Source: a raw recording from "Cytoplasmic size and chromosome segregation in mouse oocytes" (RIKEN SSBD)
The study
The authors artificially decrease or enlarge the cytoplasm of mouse oocytes (halved or doubled, with controls filmed alongside) and examine the acentrosomal spindle, the chromosomes and the control of anaphase entry in meiosis I.

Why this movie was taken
It is one of many recordings collected to compare oocytes of different cytoplasmic size. Whether this oocyte is halved, doubled or control was not recorded, nor was its stage at the first frame. Left panel: confocal fluorescence, a maximum projection of 11 planes 4 µm apart, so depth is lost. The archive names no markers; green (EGFP channel) is probably spindle microtubules and magenta (mCherry channel) probably chromosomes, both inferred. Right panel: transmitted light, middle plane only. 200 frames, about 5.04 min apart, from 0 to 1003 min; 0.119 µm per pixel, field 53 µm, so the whole cell may not be in view. 26 frames are missing and black. Jumps of the whole field are probably the microscope re-centring. Images are smoothed, gamma 0.8, with fixed contrast per channel; a weak channel can show mostly background, and bleaching is uncorrected. Nobody selected this recording for what it shows.

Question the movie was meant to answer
How do the spindle and chromosomes behave over time in meiosis I, and does this depend on the size of the cytoplasm?

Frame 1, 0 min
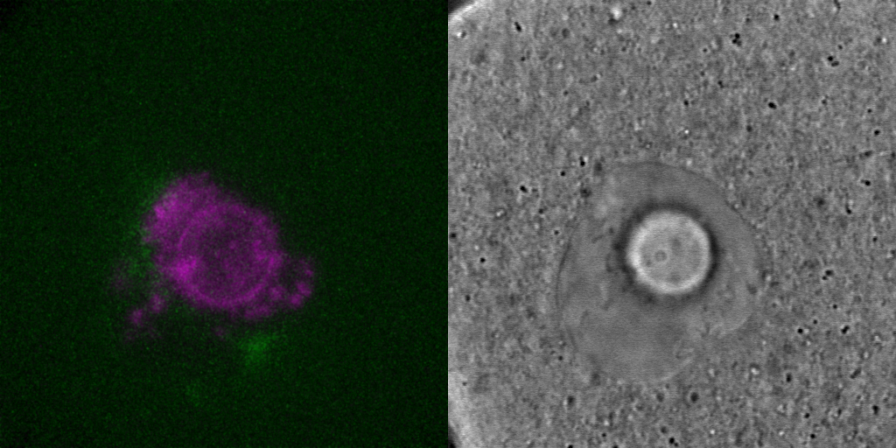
This mouse oocyte is still in prophase I arrest or only just leaving it: its large nucleus, the germinal vesicle, remains visible as a smooth area about 23 µm wide in granular cytoplasm, around a nucleolus of about 10 µm. The probable chromosome marker rings the nucleolus, with clumps beside it. This resembles the surrounded-nucleolus chromatin known from fully grown, transcriptionally quiet oocytes that are competent to mature.

Normally, Cdk1–cyclin B activation dissolves the nuclear envelope. Having no centrosomes, the oocyte then builds its spindle from many acentriolar microtubule-organizing centres and from microtubules nucleated around the chromosomes. Homologous pairs align over several hours, the spindle moves to the cortex, and APC/C activation releases the homologues, with one set going into a polar body. The spindle checkpoint should hold anaphase until kinetochores attach. The study asks whether cytoplasmic volume alters spindle organization and the strength of that restraint, perhaps by diluting chromosome-derived signals.

No spindle exists yet. The probable microtubule marker forms only faint patches at the nuclear margin, one beside an indentation, probably organizing centres with short microtubules. The uneven nuclear outline may herald envelope breakdown, but one frame cannot show that. The cell extends beyond the field, so its size class remains unknown.

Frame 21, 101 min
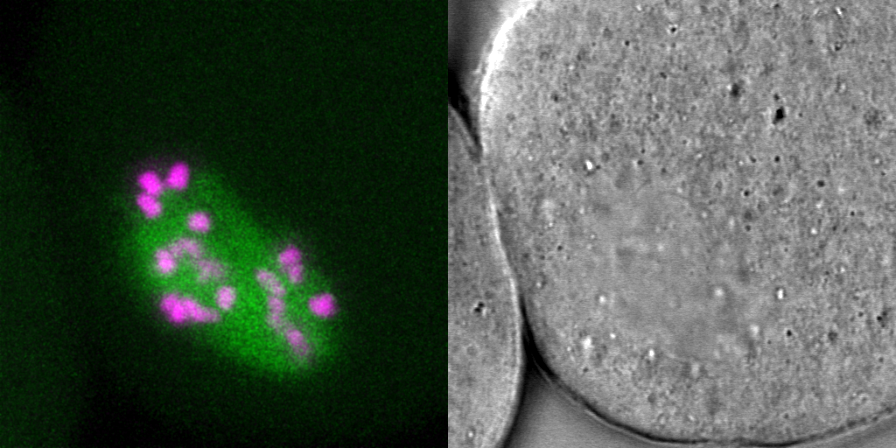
The oocyte has resumed meiosis and is building its first spindle. Between 35 and 40 min the nuclear outline broke down and the nucleolus shrank to a small bright chromatin ring, and both were gone by 50 min, the envelope breakdown expected when Cdk1–cyclin B activity rises. Chromatin had already been reorganizing: by 35 min fine strands radiated from the nucleolar rim, and a compact rod, probably a bivalent, lay apart from it. The chromatin then gathered into a tight, brighter cluster and resolved into separate compact bodies, which fits condensation by condensin.

Microtubules followed at once. The faint patches of their probable marker had faded by 20 min, but its signal spreads around the chromatin from about 55 min, roughly 15 min after breakdown, and grows steadily to fill a mass about 30 µm long by 101 min. Nucleation driven by Ran-GTP around chromosomes and by organizing centres probably feeds this growth. The mass rounds up first and lengthens after about 71 min, from about 19 to 29 µm at nearly constant width. Granules are largely excluded from it. No focused poles are evident and the chromosomes are scattered along it, some at its edge, so this is prometaphase without alignment. Outward sliding along microtubules could explain the scatter, though projection hides depth.

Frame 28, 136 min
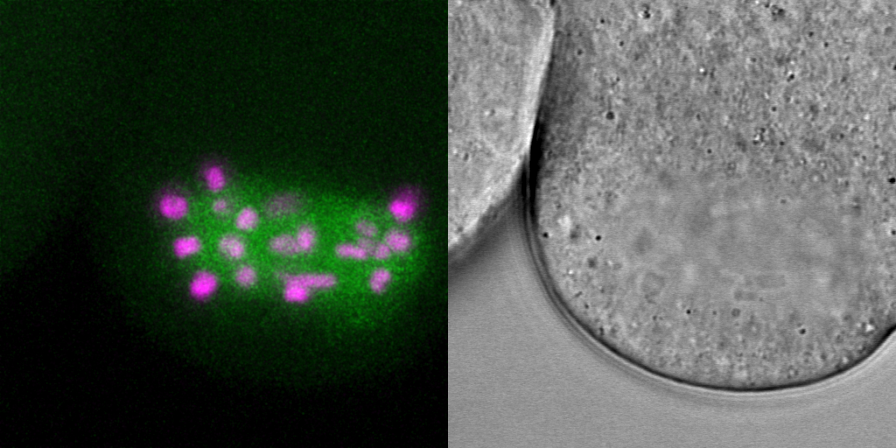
The oocyte is still in prometaphase: its chromosomes are becoming more distinct from one another but have not begun to gather at a plate. Clusters loosen into about 19 separate compact bodies, close to the 20 bivalents of a mouse oocyte, and some show as short rods. They spread a little further along the lengthening spindle, to about 30 µm from edge to edge, with bright ones at both ends of the mass. That is expected roughly 95–100 min after envelope breakdown, when kinetochore attachments are usually unstable in mouse oocytes.

The probable microtubule marker brightens to about 106 min, then dims slightly, and still shows neither fibres nor focused poles. Bleaching or depth could explain the dimming, and the smooth texture means some of the signal may be unpolymerized protein in the granule-poor region.

The mass turns by roughly 30°, but a notch in the cell surface, visible from about 116 min, turns with it. The whole oocyte is therefore probably rotating, rather than the spindle migrating to the cortex. The notch's origin is unclear; no boundary crosses the cytoplasm from it.

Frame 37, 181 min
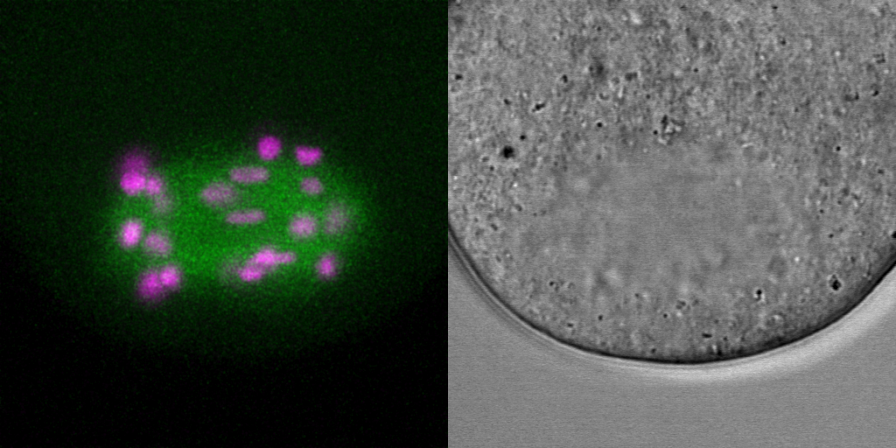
The oocyte stays in prometaphase, rearranging its chromosomes within the spindle without forming a plate. About 19 bodies still span some 26 µm, a few micrometres less than before. They shuffle by only a few micrometres, and groups persist at both ends. From about 161 min, two or three bivalents near mid-spindle lie as rods parallel to its long axis. This could mean their homologues are being pulled toward opposite poles, or that their arms simply lie along microtubule bundles; without a kinetochore marker, attachment is untested.

The probable microtubule marker now outlines a broad, blunt-ended barrel that has widened from about 15 to 17 µm while keeping its length, suggesting better-ordered microtubules but still no focused poles. Many chromosomes lie near its margins, resembling the outward sliding described in mouse oocytes, although projection makes this uncertain. About 140 min after envelope breakdown, incomplete alignment is not evidence of a delay.

The spindle has not approached the nearest cortex: its side stays about 7 µm and its centre 16–17 µm away. The whole-cell rotation stops by about 141 min. The notch, then at the limit of the field, is not in view by 151 min; it may have smoothed out or lie just outside, so its nature remains open.

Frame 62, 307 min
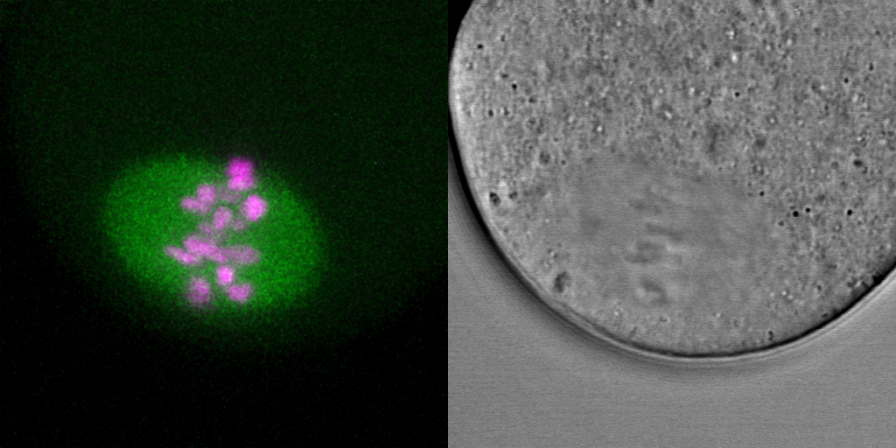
The oocyte has now congressed its chromosomes, turning the scattered prometaphase spindle into a loose metaphase I plate. The move starts at about 197–207 min, when bivalents still span about 25 µm. By 222 min one spindle end is empty, while stragglers near the other end come in later. Their spread along the spindle falls to about 18 µm then, reaches 13 µm at 252 min, relaxes to about 17 µm by 272 min and settles near 10.5 µm from 287 to 307 min. The spindle stays roughly 27–29 µm long, so the chromosomes moved through it rather than being carried in by its shortening.

Many bivalents lie as rods along the spindle axis, strengthening the earlier suggestion that homologues are being pulled toward opposite poles. Plus-end-directed motors such as CENP-E and chromokinesins probably help, but neither they nor attachments are visible. The temporary relaxation shows that gathering was not one-way, as expected while attachments are still being corrected.

About 270 min after envelope breakdown, APC/C restraint presumably still holds. The smooth, broad-ended spindle has also moved slowly sideways: its centre lies about 14 µm from the nearest cortex, compared with 16–17 µm at 181 min, and its near side about 5 µm. Gradual relocation could explain this, but a change in the imaged section could too.

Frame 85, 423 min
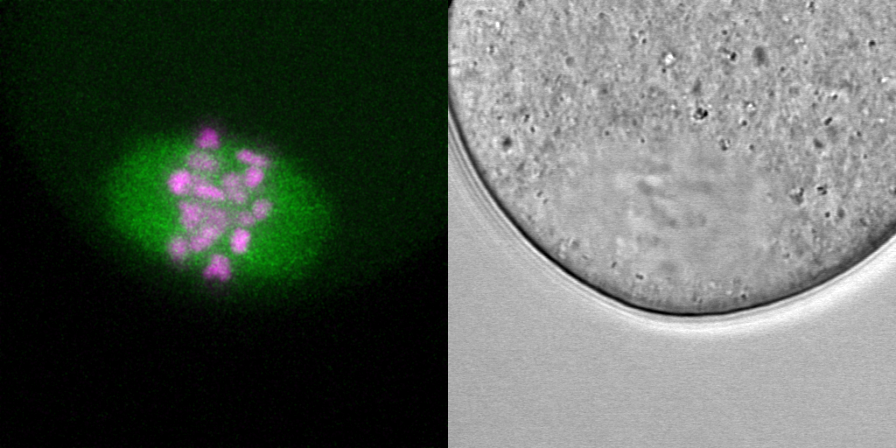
The oocyte is holding in metaphase I: its bivalents stay around the spindle equator but repeatedly tighten and loosen instead of settling into a stable plate. The band is about 8 µm deep at 328–333 min, 11–12 µm at 358–368 min, 8–9 µm again at 378–393 min, 12 µm at 403 min, 9 µm at 418 min and 12 µm at 423 min. The spindle keeps close to 27 µm and the bodies do not part into two sets, so this is not anaphase. At 403–413 min the spindle looks shorter, 24–25 µm, and the open, ring-like arrangement suggests that a plate with chromosomes around its rim is partly tilted toward us. The loosening at 358–368 min comes with no shortening, so real oscillation, perhaps from still-adjusting attachments, probably contributes.

Bright bivalents persist at the spindle's lateral margins, which fits outward sliding. About 385 min after envelope breakdown, continued metaphase is not clearly a delay; the checkpoint's activity cannot be judged here.

The spindle lies sideways to the cortex and stays broad-ended, with no pole-led migration. Its centre nevertheless edges from about 14 to 12.6 µm from the nearest cortex, continuing the slow sideways approach.

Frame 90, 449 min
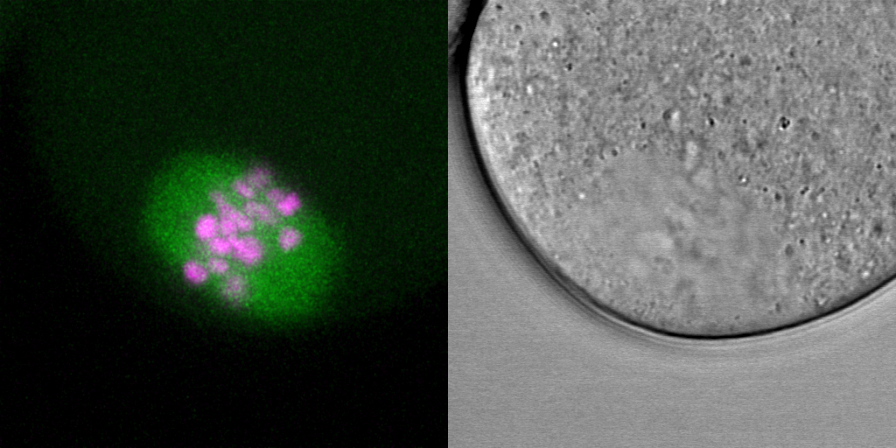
The oocyte is pivoting its metaphase I spindle so that one end leads toward the cortex. Since 423 min the long axis swings by about 20°, mostly between 428 and 438 min. The leading end closes from roughly 8.5 µm to about 4.5 µm from the cell edge, while the other end moves inward from about 7 to 13 µm. The spindle's centre barely shifts, staying about 12 µm from the cortex, so it is probably pivoting within the cytoplasm rather than being carried by rotation of the whole cell. Axis swings of up to about 20° also occurred earlier in metaphase, so this need not be a directed step toward polar body extrusion. In mouse oocytes, actin nucleated by formin-2 and Spire drives spindle positioning (PMC3128265); neither is labelled here.

The bivalents draw into a band about 9 µm deep by 444 min, then loosen to about 11 µm, with one off the equator on the cortical side. The spindle's apparent length drops from about 26.5 to 24 µm at 449 min without narrowing, so part of the loosening is probably a tilt out of the imaged plane. No two sets separate, so anaphase has not begun.

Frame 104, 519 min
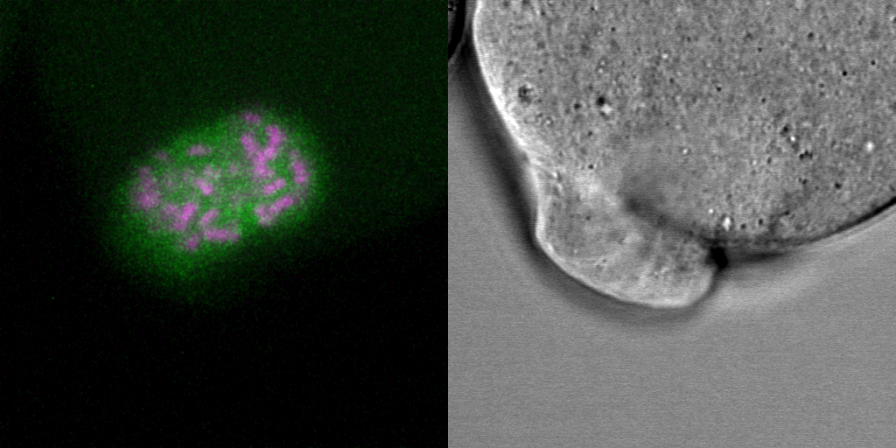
The oocyte has entered anaphase I and begun to extrude a polar body, ending its metaphase hold. Until 509 min about 19–20 compact bivalents remain in one group. By 514 min they have been replaced by more numerous, smaller, dimmer bodies while the cell surface is still smooth, so homologues had begun to part 5 min or less before the cortex changed. APC/C has presumably triggered separase to cleave arm cohesin. By 519 min the bodies form two sets roughly 10–12 µm apart, and the cortex bulges about 20 µm wide with a sharp crease at its base, probably the actomyosin furrow. A few bodies between the sets leave segregation quality unclear. Onset about 8 h after envelope breakdown is not obviously abnormal.

From 459 to 494 min the spindle is seen nearly end-on, shortening in view to 19–20 µm, with its plate filling a disc 18–20 µm across and large bivalents at the rim. By 499–514 min its centre lies about 10 µm from the cortex, 2 µm closer than before, and its projected axis runs along the surface rather than into it. In mouse oocytes, such non-perpendicular spindles furrow about 10 min earlier than perpendicular ones, because the midzone lies near the cortex (PMC6168559); the early crease here fits that.

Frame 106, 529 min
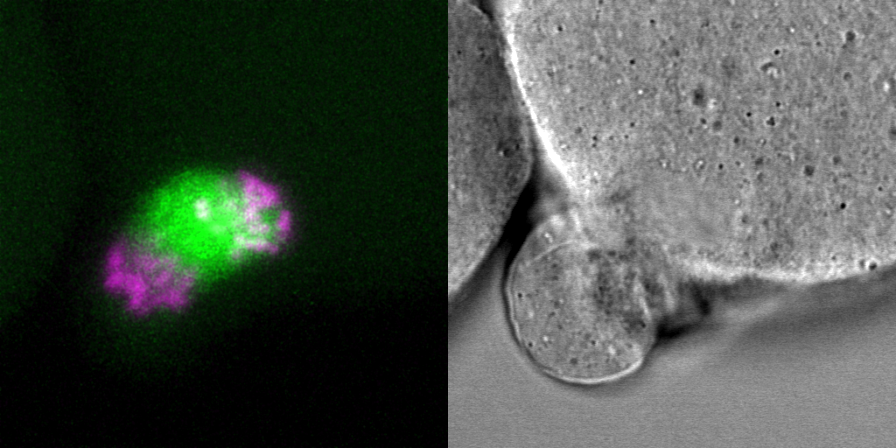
The oocyte is in anaphase I and pushing one chromosome set into its polar body. The sets move from roughly 10 to about 14 µm apart as each merges into a compact mass. The outer mass now lies inside the bulge, which has rounded to about 17 µm across above a tighter neck; the inner mass stays in the oocyte. Chromatin of the inner set overlaps the bright microtubule array, so the spindle is tilted and its true length is probably greater than it appears.

The probable microtubule marker brightens strongly between the sets while the cytoplasm stays dim, so microtubules are probably being bundled into a central spindle as Cdk1 activity falls, although a change in depth or orientation may add to the brightness. This array spans the neck, where in other cells it guides the cytokinetic furrow. Complete closure is not visible.

One chromatin body trails the oocyte's set at both 524 and 529 min, about a third of the way toward the polar body's set. It is probably a lagging chromosome, but it closes slightly on the oocyte's set between the two frames, so it is being drawn in rather than stranded at the midzone, and aneuploidy is not established.

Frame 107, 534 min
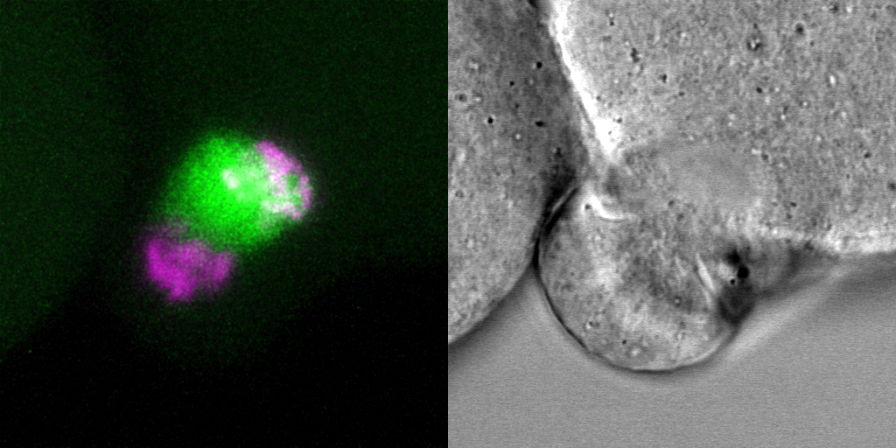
The oocyte is still in anaphase I with cytokinesis unfinished. In projection the sets stay about 14 µm apart, but the oocyte's chromatin overlaps the microtubule array, a sign that the spindle points partly along the viewing direction. The constant distance therefore cannot show that separation has stopped. The bulge broadens from about 17 to 22 µm. Cytoplasm may still be entering it, but a shifted middle plane could also widen its outline. Bright creases indent both sides of the neck, probably furrow membrane, yet the gap is not clearly narrower. The probable microtubule marker still fills a wide array between the sets, so the central spindle has not been squeezed into a midbody.

The spindle turns about 10° while the oocyte's edge keeps its direction, bringing it closer to the bulge's axis. Cortical forces or furrowing may be turning it, though tilt could contribute. Spindles that enter anaphase lying along the cortex can still divide very unequally if one end is then driven into a protrusion (PMC6168559).

The trailing chromatin body is now 3.5 µm along the axis from the centre of the oocyte's set, compared with 4.5 µm one frame earlier, with a fainter body beside it. This supports a late chromosome that is catching up with the oocyte's set.

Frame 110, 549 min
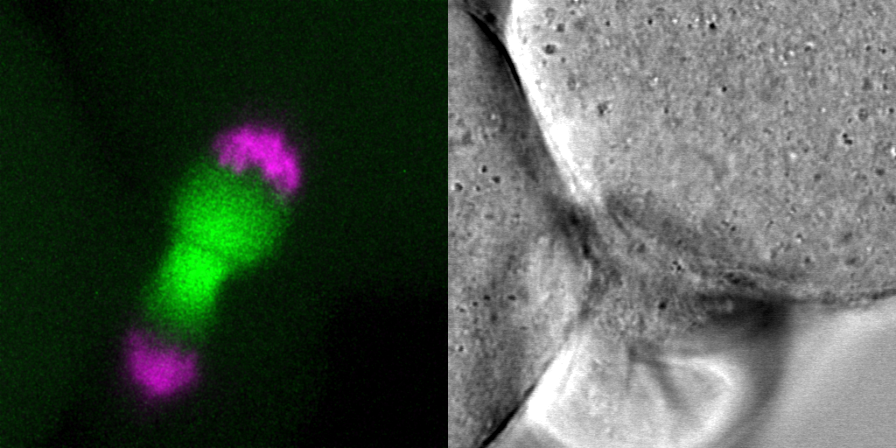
The oocyte is now elongating its anaphase spindle and beginning to pinch it in the middle. The sets move from about 14 to 28 µm apart in 15 min, fastest after 539 min, while the axis turns another 20° toward the bulge. Chromatin that overlapped the microtubule array now caps its ends, so some of the gain is probably a tilted spindle coming flat. Continuous lengthening of the array also fits anaphase B, in which microtubules slide apart at the midzone.

By 549 min the central spindle has a waist of roughly 7 µm, crossed by a thin dim line. This is probably furrow compression at the midzone, where crowded microtubule overlaps can exclude markers. It is not yet a narrow midbody, and closure is not visible; the bulge's creased surface is partly out of focus.

The trailing chromatin body reaches the inner edge of the oocyte's set at 539 min and is no longer separate by 544 min. It therefore probably rejoined that set, although shared tilt means some of its approach could be projection. This weakens the case for missegregation without excluding that it joined the wrong set.

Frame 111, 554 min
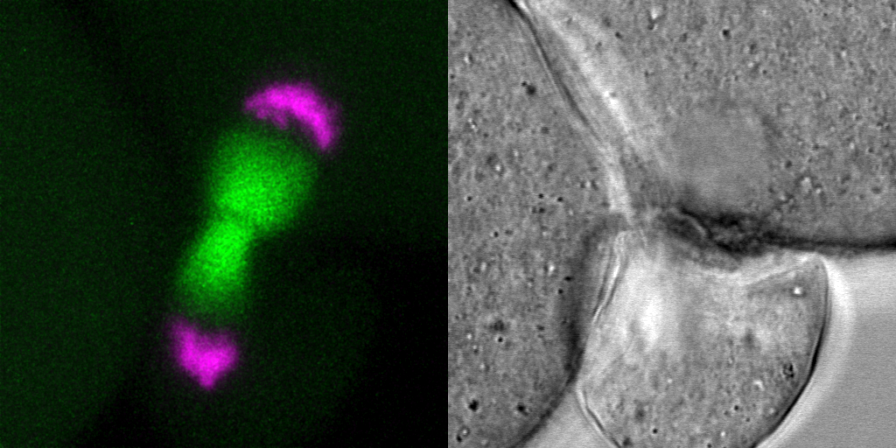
The oocyte is driving its furrow inward, squeezing the central spindle into an hourglass. The probable microtubule marker's waist narrows from roughly 7 to 4–5 µm and lies beside the dark crease between oocyte and bulge, which suggests that the actomyosin ring is compressing bundled midzone microtubules. The array remains continuous and wider than a typical midbody, so cytokinesis is incomplete.

The chromosome sets part further, from about 28 to 30 µm, while the axis turns only slightly. Elongation is therefore slowing, and because less turning is involved, this small gain is more consistent with anaphase B sliding. Both sets are compact, the oocyte's curved into a cap over its spindle end, with no separate laggard visible.

The forming polar body now comes into focus as a granular lobe about 30 µm wide, so the earlier 17–22 µm probably missed its full width, although cytoplasm may still be flowing in. It looks large, but without the oocyte's size this cannot be tied to cytoplasmic volume.

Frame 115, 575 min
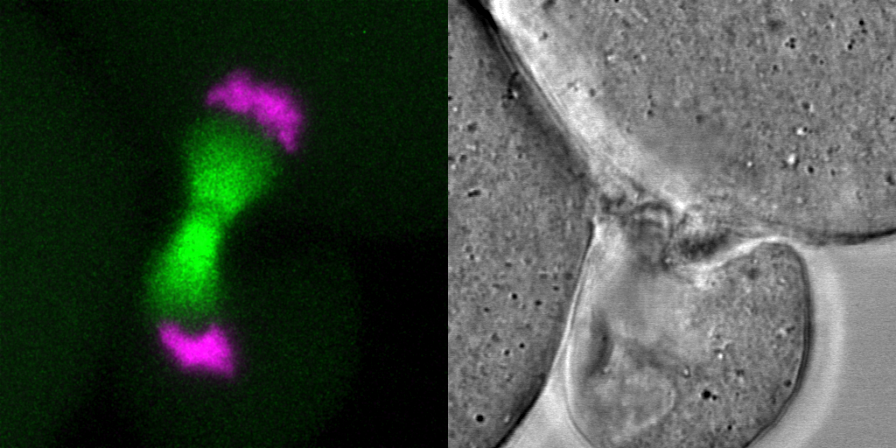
The oocyte has finished pulling its chromosome sets apart but has not yet cut off the polar body. The sets stay about 30 µm apart while the axis turns only a few degrees, so spindle elongation has essentially stopped. The waist hovers near 4 µm, little narrower than at 554 min, but the array on the oocyte side changes from a rounded bulb to a cone leading into it. Its microtubules are probably being gathered into the midzone as the furrow matures. The signal is strongest just on the polar-body side of the waist, and a faint dim line still crosses it, consistent with crowded overlaps. It is not yet a clear midbody.

The polar body's free shoulder rounds up, and its membrane curves inward toward the neck, as expected if ingression continues; a shifted focal plane may contribute. Folded membrane obscures closure. The polar body's chromosomes spread from a wedge into a transverse band, perhaps by reorientation. No laggard reappears, which further weakens the missegregation suspicion.

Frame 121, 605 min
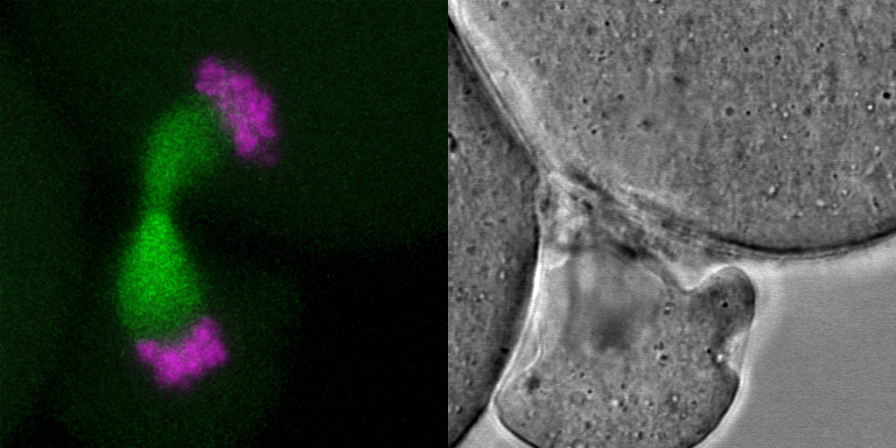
The oocyte is disassembling its half of the anaphase spindle while the furrow keeps tightening. The probable microtubule marker's waist narrows from roughly 4 to 3 µm, and a continuous bridge still crosses the neck, so abscission is not yet visible. The sets remain about 30 µm apart, confirming that elongation has ended.

The oocyte-side array dims from 580 min and by 605 min is slimmer and bent. Its chromosome set tilts about 25–30° further, lying more parallel to the nearby cortex. Probably the microtubules holding this set are being lost as the array is remodelled toward meiosis II, though no new spindle is visible. The bright midzone just inside the polar body persists through 585 min, then fades by 605 min; both chromosome sets also dim, so a depth change or bleaching may contribute.

The polar body, smooth at 585 min, is lobed and indented on its free side by 605 min. This suggests uneven cortical contraction or blebbing, although its contact with a neighbouring cell and a shifted focal plane may affect the outline.

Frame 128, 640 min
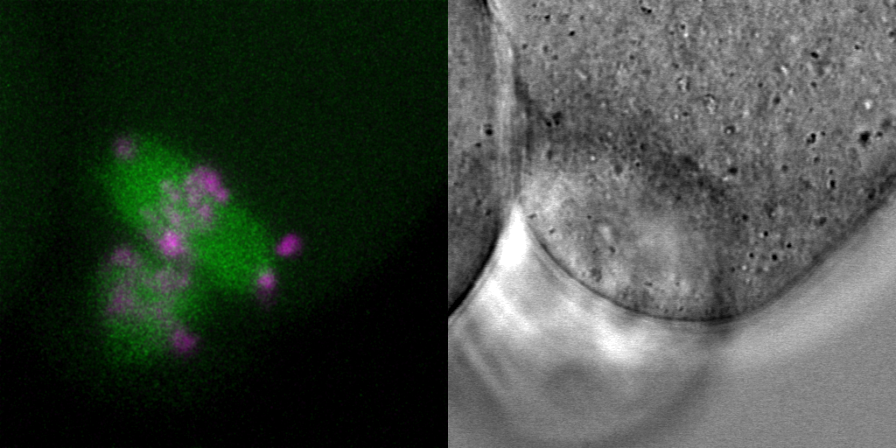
The oocyte has gone straight from anaphase I into building a meiosis II spindle. The microtubule bridge to the polar body thins to a thread at 610 min and shows a gap by 615 min. Midzone microtubules have therefore been lost or severed; membrane abscission is probable but unproven.

As the gap opens, the oocyte's compact chromosome set loosens over its remaining array. By 625 min individual chromosomes are spread along a barrel about 24 µm long, lying roughly parallel to the cortex. No nucleus re-forms, as expected when Cdk1 activity rebounds and chromosomes stay condensed; microtubules probably regrow around them. By 640 min many bodies cluster near mid-spindle, but a few remain at or beyond its ends, so this is prometaphase II, with alignment incomplete.

The polar body's chromosomes also disperse over a rounded microtubule mass, suggesting that its cytoplasm still supports M-phase assembly. Its outline smooths by 630 min. At 640 min it lies out of focus, overlapping the oocyte, so the two arrays probably overlap through cell rotation and projection rather than fusion.

